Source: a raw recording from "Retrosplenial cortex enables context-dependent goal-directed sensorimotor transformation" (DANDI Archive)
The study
Thirsty head-fixed mice learn to lick for water within 1 s of a 3 ms deflection of one whisker, but only while one of two background noises plays (they alternate every 20 trials). Licking after a 10 ms tone is always rewarded. The authors ask how context changes cortical activity between sensation and movement.

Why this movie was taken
It is one of many recordings, not chosen for its content. Awake mouse PB194 carries calcium-insensitive GFP (line inferred), a control for calcium imaging: changes reflect blood, movement or stray light. One widefield panel shows left dorsal cortex through the cleared skull; anterior is right, lateral up, midline along the bottom. The top right corner is outside the brain and can flicker. Grey shows dF/F from -2.2% (black) to +6.1% (white), minus each pixel's 25th percentile in the clip. Eight raw frames are averaged per frame, about 0.16 s apart, over 0 to 29.76 s, with light smoothing. Raw pixels are 27.8 µm, enlarged 2x; cells are not resolved. No haemodynamic, motion or bleaching correction was applied here. Brown noise plays (whisker rewarded). Events: whisker deflection 2.9 s, no lick response; tone 14.2 s, first lick about 14.9 s, water. Other movements are not listed.

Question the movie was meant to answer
Without a calcium sensor, does the signal change around the stimuli and licking, and if so where and when?

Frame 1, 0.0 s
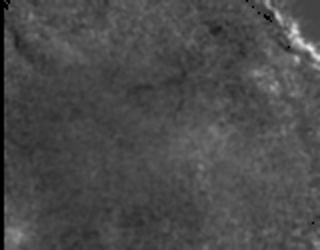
The mouse's left dorsal cortex holds GFP that cannot sense calcium, so neuronal firing should not directly change how brightly it glows. Its light still has to cross a living vascular bed. Haemoglobin in pial vessels and capillaries absorbs both the excitation and the emitted light, so dilation and greater blood volume should dim the cortex, and constriction or emptying should brighten it; GFP changes of this kind are documented in awake mice (PMC12119086). In other work, active neurons and astrocytes drive arteriole dilation over about a second, while arousal and movement change vessel tone across the whole cortex. Whisker deflection normally engages barrel cortex, and licking engages frontal and orofacial motor areas; here any such activity could appear only through blood or tissue movement. The whisker deflection and the rewarded tone with licking will test that.

At this moment, before either stimulus, blood absorption is on the high side for the clip, because most of the cortex is an even, dark grey close to the dim reference level. Thin, branching darker lines in central and lateral cortex are probably surface vessels holding slightly more blood or shifted slightly. Faint brighter patches in anterolateral cortex and at the posterior midline suggest locally less blood. The bright and dark pairing along the anterolateral brain margin fits a small displacement of the tissue edge better than physiology.

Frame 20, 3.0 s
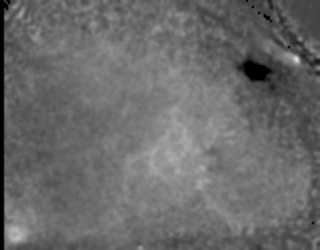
Cortical blood absorption is fluctuating spontaneously before the whisker moves. The cortex dims slightly by 0.5 s, brightens broadly by 1.0 to 1.6 s, most strongly in central cortex, partly fades by 2.1 s and brightens again by 3.0 s. A calcium-blind reporter can do this if haemoglobin volume falls and recovers, probably with arousal or vessel tone, though the rapid early rise could also include movement.

The 3.0 s frame falls about 0.1 s after the deflection. Barrel cortex shows no distinct focal response, and a vascular one would barely have begun. Instead, a compact anterolateral patch turns abruptly from bright to black while the nearby brain margin changes its pattern. Tissue displacement or changed stray light explains this better than sudden filling with blood; the whisker twitch may have triggered a movement, but one trial cannot show that.

The posterior midline patch flips dark by 1.0 s and bright again at 3.0 s, so my earlier reading of these two patches as low blood now looks doubtful.

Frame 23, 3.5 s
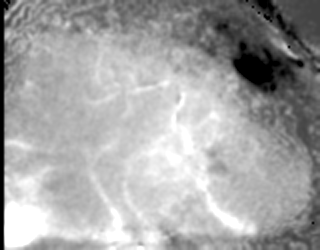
Blood appears to be leaving the cortical surface vessels, or they are narrowing, within 0.6 s of the whisker deflection. At 3.2 s the posterior midline and the midline end of a large anterior vessel brighten. By 3.5 s much of the branching network stands out laterally, and the tissue between brightens too, mostly after 3.4 s. With calcium-blind GFP this fits less haemoglobin absorption. Most vessels brighten without dark partners alongside, so a sideways shift cannot explain the whole change, but one lateral segment has a small dark flank, so some displacement probably contributes there.

The branches converging on the midline are probably veins feeding the sagittal sinus. In other work, large veins beside the sagittal sinus lose haemoglobin at the start of locomotion, before the arteries fill, and body movement changes pressure in the skull (PMC11931294), which could squeeze such veins. Arousal-driven constriction or a focus change remains possible. The change is widespread, with no barrel-cortex focus, and opposite to the dimming expected from dilation.

The anterolateral dark patch enlarges mainly by 3.2 s, still suggesting displacement or stray light. The posterior midline patch now looks more vascular than I suggested, since it brightens alongside the vessels.

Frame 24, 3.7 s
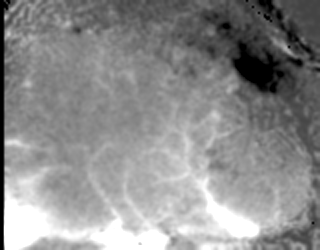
The cortical circulation now splits into two behaviours. Large vessels near the midline, probably veins draining toward the sagittal sinus, keep losing absorption: the anterior trunk and the posterior and central midline brighten and broaden. Meanwhile the lateral and central surface segments that stood out at 3.5 s largely fade, and the tissue between dims, leaving thinner branches visible. Blood may be refilling the lateral vessels and capillary bed while the large veins remain compressed or emptied; if the lateral segments are arteries, their different pressure and wall stiffness could explain the early recovery.

A reversal within about 0.16 s seems too fast for vascular muscle alone, so a brief movement or pressure change is more likely, in keeping with the displaced lateral segment at 3.5 s.

About 0.8 s after the deflection, barrel cortex still shows no separate focal dimming. The anterolateral dark patch persists.

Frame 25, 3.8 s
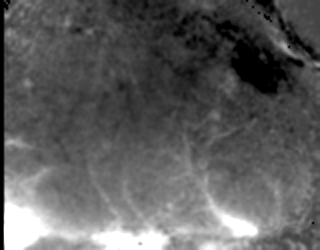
Blood absorption is rising across most of the cortex, extending the refilling I suggested at 3.7 s. The tissue between vessels dims by very roughly 2% in about 0.16 s, most deeply in lateral and central-lateral cortex and less toward the midline. The surface branches also fade and thin, and the bright part of the anterior trunk shortens, so the large veins may be starting to refill too. The midline still stays bright, which fits slower recovery there.

The dimming comes about 0.9 s after the whisker deflection, when neurally driven dilation could be starting, and the darker region may include barrel cortex. Its breadth and abruptness instead favour blood returning after a movement or pressure change. The lateral bias could reflect inflow from middle cerebral artery branches, but tilt or defocus could produce the same gradient.

Dark mottling now reaches posteriorly from the anterolateral patch along lateral cortex, so tissue displacement or stray light probably still contributes there.

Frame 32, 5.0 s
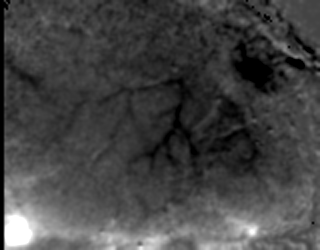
The pial arteries now appear to be dilating, and the blood they gain absorbs more of the GFP light. A dark tree emerges in lateral cortex at 4.0 s, about 1.1 s after the deflection, then extends into finer branches toward the midline until about 4.6 to 4.8 s. Its branches join laterally, as middle cerebral artery branches would, whereas the earlier bright vessels converge on the midline like veins. The delay suits arterial muscle relaxing, so my 3.8 s note gave dilation too little weight.

The posterior branches and lateral tissue recover first, leaving the anterior-central tree darkest at 5.0 s. Meanwhile the midline brightness shrinks, mainly after 4.6 s, suggesting that the large veins are refilling.

The tree extends well beyond barrel cortex, so arousal or movement probably contributes; a whisker-evoked component cannot be separated in one trial. Paired bright and dark lines anteriorly still indicate some displacement.

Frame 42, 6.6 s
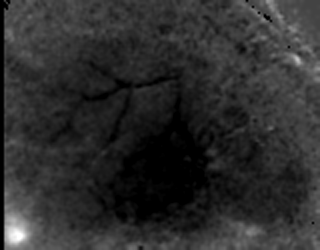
The anterior-central arteries stay dilated while more arterial branches widen and the tissue bed then fills. From 5.1 to 5.4 s the cortex brightens broadly and the tree lightens with it, yet its limbs remain about 0.7% darker than the tissue beside them, so these arteries keep their extra blood while volume partly falls around them. Dimming resumes after 5.4 s, and by 6.1 s the tree thickens and its posterior limbs, which had recovered by 4.8 s, darken again. Tissue between the anterior-central branches then dims by about 2% between 5.9 and 6.6 s, and they merge into one dark territory, as expected when capillaries fill after their feeding arterioles. The bed fills far more than after the 4.0 s onset, when it stayed near reference. The arteries cannot be ranked in the same way, because both phases reach the display's black limit.

This territory lies medial to the expected barrel cortex, perhaps in limb sensorimotor cortex, and deepens over 3 s after the deflection. Unlisted body movement or arousal is therefore a likelier cause than the whisker input.

The midline veins brighten again at 5.9 s, then dim by 6.6 s. The anterolateral dark patch vanishes abruptly by 5.4 s, supporting displacement or stray light.

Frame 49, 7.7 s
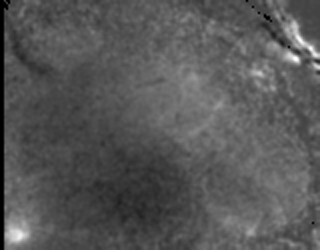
The dilated arteries are narrowing back toward baseline, and the tissue they supply empties more slowly. The arterial branches re-emerge as separate lines within the dark territory by 6.7 to 6.9 s, pale through 7.0 s and have nearly vanished by 7.5 s, leaving only a short lateral segment at 7.7 s. A diffuse, shallower dark area remains in medial central cortex without visible branches. That order supports my capillary-filling reading at 6.6 s: feeding arterioles regain tone first, while blood lingers in capillaries and small veins, as reported in other work.

Anterolateral-central cortex brightens most, mainly after 7.0 s, so blood volume there probably falls sooner than medially. A thin bright vessel just anterior to the fading tree may be narrowing or emptying.

Displacement probably contributes: bright-dark pairing at the anterolateral margin strengthens, and a dark posterolateral vessel appears, disappears and returns between neighbouring frames. Nearly 5 s after the deflection and well before the tone, this recovery looks spontaneous or movement-related.

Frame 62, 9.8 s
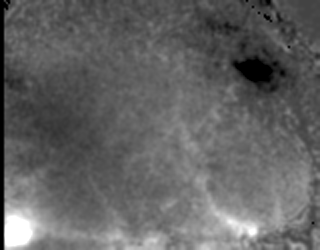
The medial cortical bed finishes emptying while posterior-central tissue refills slightly, and the midline veins go through two more rapid episodes of low absorption. The medial central dark area lightens after 8.0 s. Posterior-central tissue, by then bright again, dips a second time by about 0.4% at 8.5 and 9.1 s and is back near reference by 9.8 s, leaving a shallow posterior remnant. No dark arterial branches appear there, so delayed drainage and weak local dilation are both possible.

The anterior trunk brightens by 8.0 s, fades by 8.6 to 9.4 s and brightens again by 9.8 s; the posterior midline stays bright and broadens at the end. The anterolateral dark patch returns abruptly between 9.4 and 9.6 s, too fast for ordinary vascular filling, as the margin pattern changes. This repeats much of the 3.0 to 3.7 s pattern without a listed stimulus, so the pattern does not need one, although the whisker could still have triggered the first. A spontaneous movement that displaces tissue and compresses veins is likely, although the 8.0 s brightening occurred without the patch.

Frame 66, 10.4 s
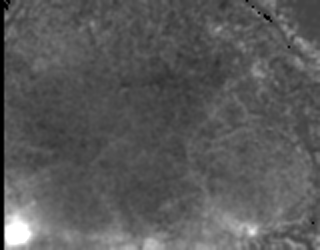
Blood absorption is rising again across the cortex as the brief episode of tissue displacement and venous emptying ends. The anterolateral dark patch barely changes until 10.1 s, shrinks to a speck at 10.2 s and is faintly bright by 10.4 s, as the nearby margin also brightens. This speed fits tissue or stray light returning toward its earlier state, not blood draining. The anterior trunk outlasts the patch, staying bright at 10.2 s and fading mainly by 10.4 s, which suggests that this probable vein is refilling or being released from compression. The posterior midline stays bright, although its halo shrinks.

Central and anterior-central tissue dims over the same interval, so the posterior remnant stands out less; it has not clearly emptied. This resembles the refilling at 3.8 s, but then the patch outlasted the dimming, so displacement and blood changes are only loosely coupled. A faint dark line in lateral-central cortex could be an artery starting to dilate, but one frame cannot establish that. No listed stimulus accompanies these changes.

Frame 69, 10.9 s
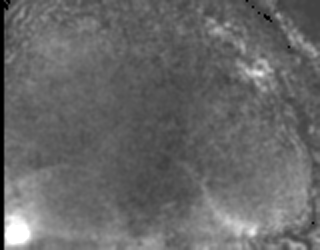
The midline veins refill abruptly and then empty again within half a second. At 10.6 s the anterior trunk turns from a bright streak into a thin dark line extending into central cortex, the posterior midline falls from white to near black, and the whole cortex dims. Both vessels are nearly neutral at 10.7 s and bright again by 10.9 s, as the tissue around them lightens. The trunk reverses sign along the same course, which fits changing blood content better than sideways shift, although focus could contribute. Such swings are too fast for vascular muscle; changing venous pressure from breathing or body movement is likelier.

The episode I called ending at 10.4 s had therefore only paused. The anterolateral patch stays bright and enlarges by 10.9 s, so venous emptying again occurs without its dark state, as at 8.0 s. The possible artery in lateral-central cortex fades by 10.7 s, which gives no support for sustained dilation there. A shallow dark band remains in central cortex, while posterior tissue has lightened. No listed stimulus occurs here.

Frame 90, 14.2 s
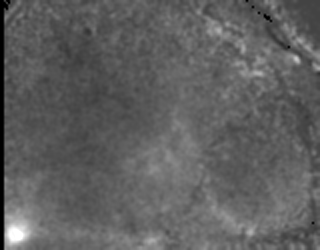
The central pial arteries now appear to narrow, the reverse of their earlier dilation, and the tissue they feed loses blood. After a last dim phase at 11.5 s, the cortex brightens broadly by 12.5 s, and a bright tree whose limbs join laterally, like middle cerebral artery branches, stands out at 12.8 to 13.1 s. By 13.8 s its stem and lateral limb fade as their calibre probably recovers, but the medial limbs stay faintly outlined within a diffuse bright patch that lingers in medial central cortex through 14.2 s. The larger arteries thus recover before the bed, mirroring 6.6 to 7.7 s. Dilation near 6 s and narrowing near 13 s would suit slow vasomotion, which in awake mice is strongest near 0.07 and 0.1 Hz (PMC12361817), though one cycle cannot establish it.

The midline veins fade while tissue brightens, then brighten again by 13.8 s as lateral and posterior tissue refills, so the two compartments can move oppositely.

The tone has only just arrived and licking has not begun. Any response will therefore ride on refilling already under way.

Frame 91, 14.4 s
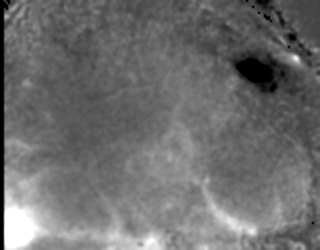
The mouse's veins near the midline abruptly lose absorption within about 0.2 s of the tone, before the first lick at 14.9 s. The anterior trunk becomes a continuous bright streak, the posterior midline spreads as a saturated patch, and thin branches leading to the midline brighten with them. That convergence supports the venous reading: blood is probably being squeezed out by a pressure change, though focus could contribute. The tissue between changes much less, and the bright medial central patch persists, so the capillary bed has not followed. Neurally driven dilation would be slower and would dim the cortex.

The anterolateral patch turns black at the same moment as the brain margin changes, again suggesting displaced tissue or stray light. Both stimuli have now been followed by this pattern within about 0.2 s. In another recording of this mouse the patch also darkens about 0.2 s after a whisker deflection and a tone, before the licks, but not after a trial without a stimulus. Triggered movement is therefore likely, although the 9.8 s episode shows that it also occurs spontaneously. A startle or preparation to lick could be responsible, but licking itself cannot.

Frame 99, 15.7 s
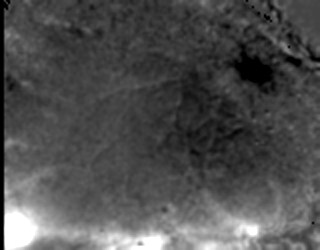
Blood is now filling anterior-central cortex, probably through dilating arterioles, while the larger veins only partly refill. The anterior trunk is brightest at 14.6 s, before the first lick, and stays bright until 15.2 s. It then fades to a remnant at its midline end, while the posterior midline stays saturated.

Anterior-central tissue darkens faintly by 15.2 s and clearly by 15.5 s, about 1.3 s after the tone and 0.6 s after the first lick. That delay resembles the dilation after the whisker deflection. Movement contributes at 15.5 s, because fine dark lines there have bright partners, like relief, as expected if licking shifts the brain. By 15.7 s this pairing weakens but the tissue between is darker, so added absorption probably underlies it.

The territory may include motor cortex engaged by licking, though tone-driven arousal would fit too. The rest of cortex also dims, continuing the refilling before the tone. The anterolateral patch enlarges, then shrinks slightly but remains black, so displacement or stray light persists.

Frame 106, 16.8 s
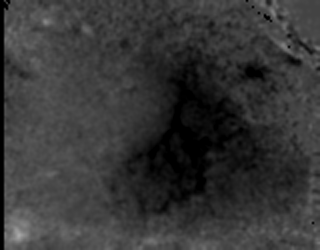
Pial arteries in anterior-central cortex are dilating strongly, and the bed they feed is filling. A dark tree, its stem lateral and its limbs reaching toward the midline like middle cerebral artery branches, emerges by 16.0 s, about 1.1 s after the first lick. It thickens through 16.6 s without bright partners, so added blood explains it better than displacement. By 16.8 s tissue between the limbs has darkened until they partly merge, the artery-then-bed order seen near 6 s. Posterior cortex changes little.

The midline veins refill meanwhile: their brightness shrinks mainly after 16.0 s, leaving a faint posterior remnant. Pressure release, and perhaps the extra inflow, could do this. The anterolateral patch shrinks, enlarges and shrinks again while the tree grows steadily, so the two have separate causes.

The central core also dilated near 6 s without a listed lick, so shared movement or arousal probably contributes. But the territory now lies farther anterior and lateral, taking in the approximate tongue and jaw sensory and motor areas while leaving whisker barrel cortex almost unchanged. That shift would suit licking, although one trial cannot separate it from reward or arousal.

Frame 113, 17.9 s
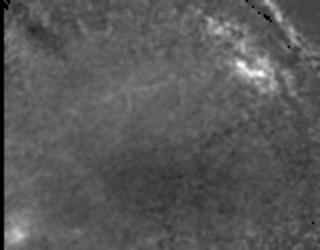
Blood in the anterior-central arteries and their bed reaches its peak and is then lost quickly. From 17.0 to 17.3 s the tree and its bed merge into one dark territory, whose true depth is hidden at the display's black limit, and lateral and posterior tissue also dims by 17.3 s. By 17.6 s the stem has almost disappeared and most of the territory has lightened, leaving a shallow medial central remnant at 17.9 s. Clearing from feeding vessels first and medial bed last repeats 6.6 to 7.7 s, but faster. A loss this large within about 0.3 s seems too quick for arterial tone alone, so a pressure or movement change, perhaps as licking changes, probably helps empty the bed.

The posterior midline brightens sharply to 17.3 s, when the tissue is dark, then fades as the tissue clears, moving oppositely. The anterolateral patch flips from black to bright by 17.0 s, before the tree clears, so displacement or stray light does not explain the dilation's end. A thin bright vessel in lateral-central cortex by 17.8 s may be narrowing or emptying.

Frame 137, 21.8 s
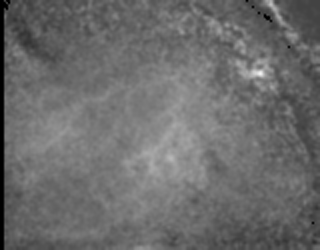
The midline veins empty once more just before the pial arteries make a brief dilation, now farther posterior and lateral; anterior-central arteries then narrow and their bed loses blood. By 18.6 s most of the medial remnant has cleared. The trunk and posterior midline brighten to a peak at 18.9 s. Over the next 0.3 s they fade as the whole cortex dims, and at 19.2 s a dark tree stands out in lateral-central cortex, along the vessel that was bright at 17.9 s. This reversal on a fixed course fits changing calibre better than sideways shift. It comes over 4 s after the first lick and has largely gone by 19.8 s, so movement or pressure may add to the abrupt dimming. The order, veins first and dark arteries after, resembles that following the whisker and the tone, but here no stimulus is listed and the anterolateral patch stays bright.

A bright anterior-central tree then emerges by 20.5 s, and the tissue around it brightens through 21.8 s, again vessel before bed. This narrowing about 8 s after the one near 13 s modestly supports slow vasomotion, although recovery after reward-related dilation is also possible.

The posterior midline fades by 21.1 s as tissue brightens.

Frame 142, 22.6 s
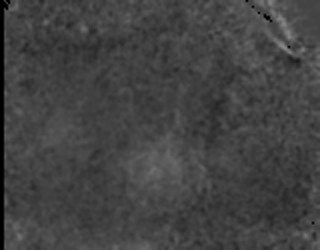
Blood absorption falls abruptly in the midline veins and then rises across the whole cortex within about 0.8 s, with no listed stimulus and more than 7 s after the first lick. At 21.9 s the anterior trunk, a thinner central tributary and the saturated posterior midline brighten together while lateral branches sharpen, as at 3.5 and 14.4 s. A brief squeeze of blood from these probable veins fits that speed better than vascular muscle. The trunk fades from 22.2 s and is almost gone by 22.4 s, as tissue dims nearly everywhere. Veins and bed refill together, as at 10.4 s.

The narrowed anterior-central tree also becomes fainter by 22.6 s within the dimmed cortex, leaving a diffuse pale patch in medial central cortex, again vessel before bed.

The anterolateral patch turns black with the venous emptying, outlasts most of it and vanishes by 22.6 s, so displacement or stray light accompanies the event. A second unprompted episode makes spontaneous movement a sufficient cause. It does not undo the close timing after both stimuli, since one kind of movement can be either spontaneous or triggered. No dark arterial tree follows this time, so venous emptying does not always lead to dilation.

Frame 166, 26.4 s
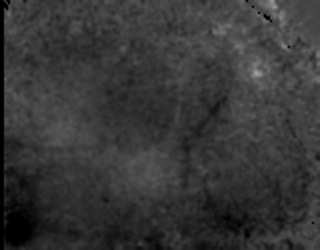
The anterior-central arteries, still narrowed since about 20 s, narrow slightly further, and blood repeatedly fills the midline veins. Most of the cortex brightens by 23.2 s, with thin pale branches laterally. From 24.5 s the surrounding tissue dims, while the medial central patch persists and its converging limbs sharpen to a peak at 25.6 to 25.8 s. This local loss of absorption fits arterial constriction better than a whole-brain pressure change. By 26.4 s the limbs become fainter and a diffuse patch remains, again vessel before bed. The tree never returns to neutral after 20 s, which fits sustained constriction better than a regular 0.1 Hz cycle.

The posterior midline and anterior trunk turn dark abruptly at 25.4 s, recover by 25.9 s and darken again by 26.4 s. A dark vessel then also runs from central cortex toward the anterolateral side, a branch that stayed pale at 10.6 s. These are probably veins engorged by raised venous pressure, though focus could contribute. The anterolateral patch, bright until 25.6 s, is black only at 25.9 to 26.1 s, while the midline veins are back near neutral, so tissue displacement probably accompanies the change. No listed stimulus occurs here.

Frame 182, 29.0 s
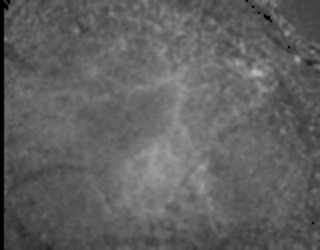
The midline veins stay engorged for about 2.5 s while the central arteries remain narrowed, so arteries and veins hold opposite states. The posterior midline stays black from 26.4 to 28.8 s, longer than the brief refilling at 10.6 s, and the anterior trunk darkens further to about 28.3 s. The dark branch in central cortex persists too, standing out most at 27.5 to 28.0 s. Trunk and posterior midline then return to near neutral within one frame at 29.0 s, which suggests that venous pressure stays raised and then releases abruptly.

The bright arterial tree is distinct again by 27.0 s and persists through a mild tissue dimming at 27.7 to 28.2 s, when the veins are fullest. Its medial bed brightens at 28.3 s and again as the veins release at 29.0 s. Constriction had thus only weakened at 26.4 s. Tissue and veins mostly gain and lose blood together here, as a shared pressure change would predict, while arterial tone follows a slower course.

The anterolateral patch and brain margin are brightest while the veins are full, and fade as they clear: the reverse of the 14.4 s pattern. A shared movement or shift in brain position probably couples them, though loosely, and no listed stimulus occurs here.

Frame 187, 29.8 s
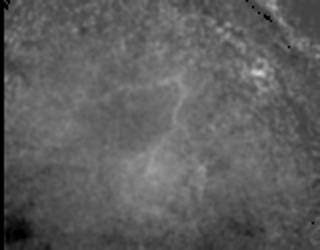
The posterior midline veins refill again, then partly ease, while the central arteries stay narrowed. The posterior midline turns black by 29.1 s and remains dark to the end over a slightly smaller area, and the anterior trunk, dark at 29.1 s, is close to neutral by 29.8 s. The release at 29.0 s was therefore momentary. The arterial tree softens as the tissue dims slightly and ends as a thin, continuous pale line running to the still-bright medial bed. It stands out about as much as at 29.0 s, so constriction is maintained rather than clearly strengthening.

The anterolateral patch turns black at 29.1 s, enlarges at 29.3 s and is bright again by 29.4 s, while the posterior veins stay full. This weakens the inverse coupling I proposed at 29.0 s: displacement or stray light can accompany either venous state.

No listed stimulus occurs here. Across the clip, calcium-blind GFP changes by several percent after both stimuli and licking, but also without them, so one trial cannot assign these vascular and movement signals to the task.

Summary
GFP here cannot report calcium, so the signal follows blood absorption and tissue movement. Pial arteries, probably middle cerebral artery branches, feed a capillary bed that drains partly through veins near the midline. After the whisker deflection (2.9 s), probable veins lost absorption at 3.2 s and surface vessels by 3.5 s, then tissue dimmed by 3.8 s. A dark arterial tree appeared at 4.0 s, suggesting dilation. Its anterior-central part stayed dilated to about 6 s, when more branches darkened and the bed filled by 6.6 s. Arteries cleared first and the bed later (6.7 to 8.8 s). They narrowed near 13 s. The veins brightened at 14.4 s, before the first lick (about 14.9 s), and the arteries dilated from 15.5 to 17.3 s, then cleared quickly. A brief, more posterior dilation came at 19.2 s. The central arteries then stayed narrowed from about 20 s to the end, most clearly after 25.6 s, while the midline veins were mostly engorged from 26.4 s. Rapid vein and margin changes also occurred without listed stimuli.

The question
Partly. The signal clearly changes by several percent without a calcium sensor. After whisker deflection, the midline and surface vessels brighten at 3.2 to 3.5 s, tissue dims at 3.8 s, and a dark central arterial tree follows at 4.0 to 5.0 s. After the tone, the midline vessels brighten at 14.4 s, before licking; anterior-central cortex, including the approximate tongue and jaw areas, darkens clearly from 15.5 s, most by 17.3 s, after licking begins. No separate barrel-cortex response is visible. An anterolateral patch turns black within about 0.2 s of both stimuli, probably through displacement or stray light. In another recording of this mouse it does so after both a whisker deflection and a tone, but not after a trial without a stimulus, so triggered movement is likely. Similar changes without listed stimuli (6.6, 9.8, 10.6, 21.9 and 26.4 s) mean one trial cannot show that the stimuli or licking caused any particular vascular change.

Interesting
1. The same arterial tree is dark at 5.0 s and pale at 29.8 s. This could mean that its calibre swings above and below a resting level. I am fairly confident of an absorption change, less so of calibre. Two-photon diameter measurements with pupil and body tracking would test it.

2. Tissue darkening and clearing often lag the arteries (5.9 to 7.7, 13.1 to 14.2 and 16.0 to 16.8 s), suggesting that blood passes from feeding arteries to bed with a delay. Confidence is moderate, because movement overlaps and black saturates. Two-wavelength reflectance imaging and lag maps over many events could test it.

3. Midline veins lose blood about 1 s before the arteries darken, after the whisker (3.2 then 4.0 s) and after the tone (14.4 then 15.5 s). A second control mouse shows the same order around two licks, but only a brief midline brightening after an unlicked whisker deflection. Locomotion in other work also empties large midline veins before arteries fill (PMC11931294), possibly making space for inflow. Over fast changes the anterior trunk and tissue usually brighten together, so the veins oppose arterial tone only slowly (4 to 6 and 26 to 29 s). Confidence is moderate, since 9.8 and 21.9 s show venous emptying without a clear dilation. Recording pressure, breathing, licking and axial brain movement together would discriminate.

